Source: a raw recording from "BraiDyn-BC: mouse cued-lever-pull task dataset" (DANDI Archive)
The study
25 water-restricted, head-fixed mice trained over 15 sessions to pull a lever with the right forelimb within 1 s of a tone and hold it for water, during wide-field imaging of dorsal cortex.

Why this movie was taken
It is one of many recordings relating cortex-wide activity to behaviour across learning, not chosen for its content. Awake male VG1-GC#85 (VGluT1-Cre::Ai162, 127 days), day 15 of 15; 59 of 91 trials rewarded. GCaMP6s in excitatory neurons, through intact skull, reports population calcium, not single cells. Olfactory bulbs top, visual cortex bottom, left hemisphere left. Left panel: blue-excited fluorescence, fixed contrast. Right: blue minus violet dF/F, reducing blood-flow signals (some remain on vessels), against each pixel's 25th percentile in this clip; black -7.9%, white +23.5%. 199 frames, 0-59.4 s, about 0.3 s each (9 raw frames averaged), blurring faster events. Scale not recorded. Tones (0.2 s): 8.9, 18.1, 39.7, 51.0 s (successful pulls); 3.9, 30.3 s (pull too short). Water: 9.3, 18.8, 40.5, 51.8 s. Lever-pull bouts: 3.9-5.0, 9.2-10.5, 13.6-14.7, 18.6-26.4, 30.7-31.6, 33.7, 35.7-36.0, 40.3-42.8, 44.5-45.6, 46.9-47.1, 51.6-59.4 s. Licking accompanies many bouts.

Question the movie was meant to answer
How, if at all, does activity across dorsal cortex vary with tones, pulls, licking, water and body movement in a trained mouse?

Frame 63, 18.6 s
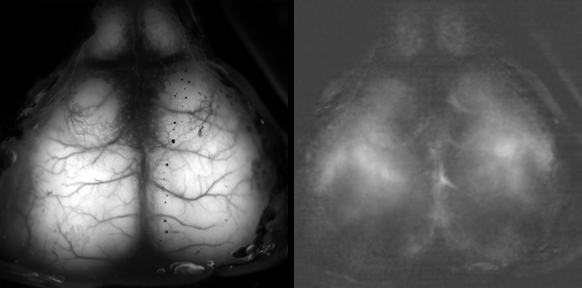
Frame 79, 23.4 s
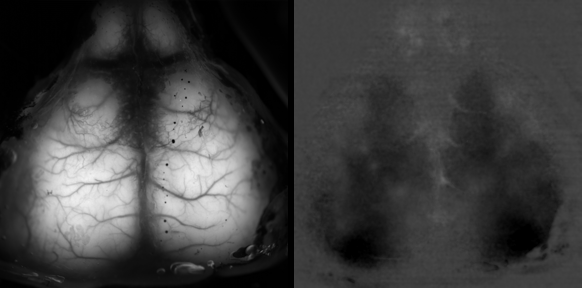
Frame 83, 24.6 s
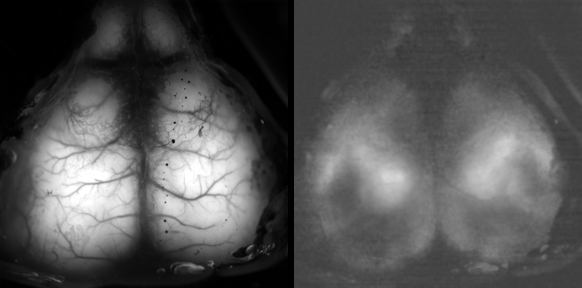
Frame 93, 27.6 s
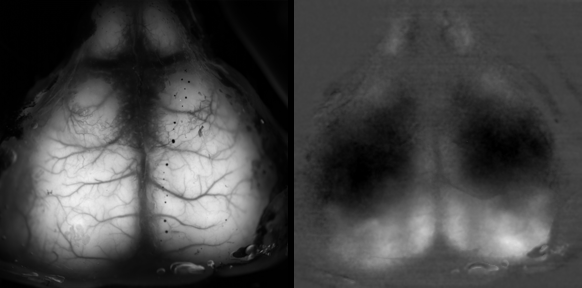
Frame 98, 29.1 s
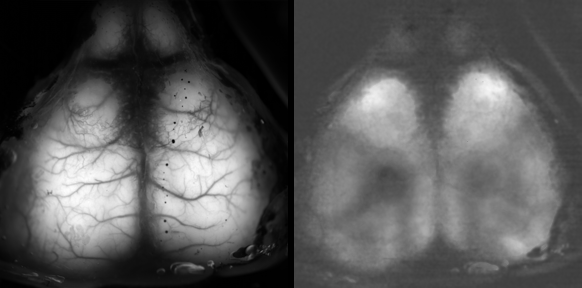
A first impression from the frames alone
Medial frontal spots and barrel patches light together in the still mouse, while neighbouring anterolateral cortex is deeply low. Seen: at 16.8 and 39.0 s paired medial frontal spots coincide with lateral patches and very low anterolateral cortex. At 30.3, 39.9 and 51.0 s the wider frontal field coincides with barrel patches, often brighter on the left. The load sensor is near silent and recorded licks are absent before most of these frames. Established: whisker motor and barrel cortex are reciprocally connected. Inference: part of what looks like generic anticipation may be a whisker loop starting to whisk before the expected tone, or a covert preparatory state in that loop. This would give the frontal-before-limb order a concrete motor explanation that a load sensor misses.

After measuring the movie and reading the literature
Likely whisker areas light together in still mouse
In a nearly motionless trained mouse, paired brain patches that sit roughly where whisker-movement and whisker-touch areas lie brighten together, but a mouse resting with no task shows the same pattern, so it looks like a known resting network; whether the whiskers moved was not recorded here.

The decisive test could not be run: no whisker trace or face video is available here, and the dataset's published keypoints include no whiskers [25]. Whisking therefore stays an inference, as do the area names.

What is seen is real. At 16.8 s paired medial frontal spots and paired lateral patches are bright while anterolateral cortex is at the display floor; at 39.0 s the arrangement returns [1,9]. The raw blue signal shows the same, though the blood-flow subtraction deepens the low [12,30]. Averaging nine frames blurs timing but cannot make two distant spots. Left patches are brighter in three of the five named frames, equal in one and dimmer in one [9,30].

Medial frontal and lateral activity are coupled beyond the global signal in five of six movies and three of four mice [19,37]; the movie of mouse #130 shows none. When the lateral point is chosen in one half of a clip and tested in the other, 19 of 24 hemisphere-halves reach the 97th percentile of equally distant pairs. A fairer comparison, in which other places also search for their best partner, is less kind: 16 of 24 reach the 90th percentile and six the 95th. In two movies medial frontal cortex also correlates with anterolateral cortex. The coupling is thus preferential rather than exclusive [37].

The low anterolateral cortex is not a partner of the spots. It was low before they appeared, and was below -5 % in only three of ten medial frontal rises [9,37]. I read it as orofacial and limb cortex idling between bouts (inference).

Nor does the pattern need a task. One resting mouse, with no tones, licks or rewards, shows the same spots and patches, also in its quiet part [27,37]. Anticipation may still shape when the network fires: medial frontal activity is raised before tones in two of five task movies, both from this mouse. A third session of this mouse and two other mice show nothing, and the lateral patch is not significantly raised before tones in this clip [30]. The 3-4 s interval, extended by early pulls, makes tones partly predictable [20].

Medial frontal cortex leads the lateral patch by more than 0.4 s in four of ten rises and is nearly simultaneous in the rest [16]. That lead is longer than simple feedback from whisking would give, so it counts against my reading in those events.

I found nothing on this in the parts of the source paper I read; its figures could not be viewed [31,35]. The nearest opened paper already reports bilateral barrel and motor co-activation in spontaneous wide-field GCaMP activity in awake mice [32]; excitation of whisker motor cortex before spontaneous whisking is also known [26]. What remains new is a weak pre-tone lead in one mouse. The observation is sound and ordinary.

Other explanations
1. Anticipation of a partly predictable tone. For: MF high before 5 of 6 tones in main; significant in 2 of 5 task movies [30]; interval 3-4 s, extended by early pulls [20]. Against: 3 of 5 task movies show nothing, one from the same mouse; B not raised in main; same map at rest. About 30 % as a modulator of timing, about 8 % as sole cause.
2. Active orofacial suppression as after a whisker stimulus (PMC8285666). Against: AL was low first; AL was below -5 % in only 3 of 10 rises [9,37]. About 7 %.
3. General arousal or a broad fronto-lateral activation, not a whisker circuit. For: fairer null, AL correlation in other2 and other5 [37]. Against: separate focal spots by eye, coupling left after removing global mean and usually AP [16,37]. About 15 %.
4. Blood-flow or display artefact. Against: same in raw blue [12,30]. About 3 %.
5. Lateral patch is not barrel cortex. No atlas to exclude it. About 12 %.
Rivals overlap, so figures do not add to 100.

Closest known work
PMC5328594 (opened, passages [32]), nearest: wide-field GCaMP in awake and anaesthetised mice; a barrel neuron's spikes gave a map with strong, specific signal in barrel and motor cortices of both hemispheres, described as a consensus network reflecting long-range connections. Same: bilateral barrel-motor co-activation in spontaneous activity. Differs: spike-triggered averages, no task, no anterolateral low. What is left as new: only the possible pre-tone timing in one mouse.
PMC5196025 (opened, passages [26]): wM1 defined by wS1 input; layer 5 firing precedes spontaneous whisking. Same circuit; no wide-field map or reward cue.
PMC8285666 (opened, passages [21]): whisker stimulus excites whisker cortex, orofacial areas decrease, then frontal ramp; much of the delay activity reflects anticipatory movement. Differs: stimulus-locked; here the low comes first.
PMC10860602 (not opened; abstract in search [13,14]): interareal inputs for whisking signals in wS1.

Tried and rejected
Clipping as source of the AL low: rejected in raw blue [12]. Global mean as sole cause: rejected [16]. AP explaining the link: not over the whole clip (partial MF-B 0.40/0.42; AP-B -0.03/-0.18 [16]), but one right-hemisphere half falls to 0.12 [37]. My first percentiles let the lateral point be searched, which flattered them; split-half and searched-partner nulls replaced them [37]. My first count of 'AL low in 2 of 8 rises' left out two rises and is replaced by 3 of 10. Template matching of frame 57 (best r 0.44-0.74 elsewhere) only located frames [19]. A threshold detector found 10 frames in the resting movie, 6 in other6, 3 in main, 1 in other2, 0 in other3 and other4, and misses frame 57 [30]. Half-rise values for windows 25-27 and 47-48 s were unusable [16]. Not run, data absent: whisker or pupil alignment, raw frame rate, atlas overlay, whisker trimming.

Processing: 9-frame averaging blurs lags below about 0.3 s and could merge separate events, but cannot create two distant spots. Wide-field projection mixes depth and scattered light, so spots are population signals. The one-minute excerpt limits tones to 2-9 per clip. Global regression forces negative correlations, so percentiles are used. The 25th-percentile baseline makes 'low' relative to this clip.

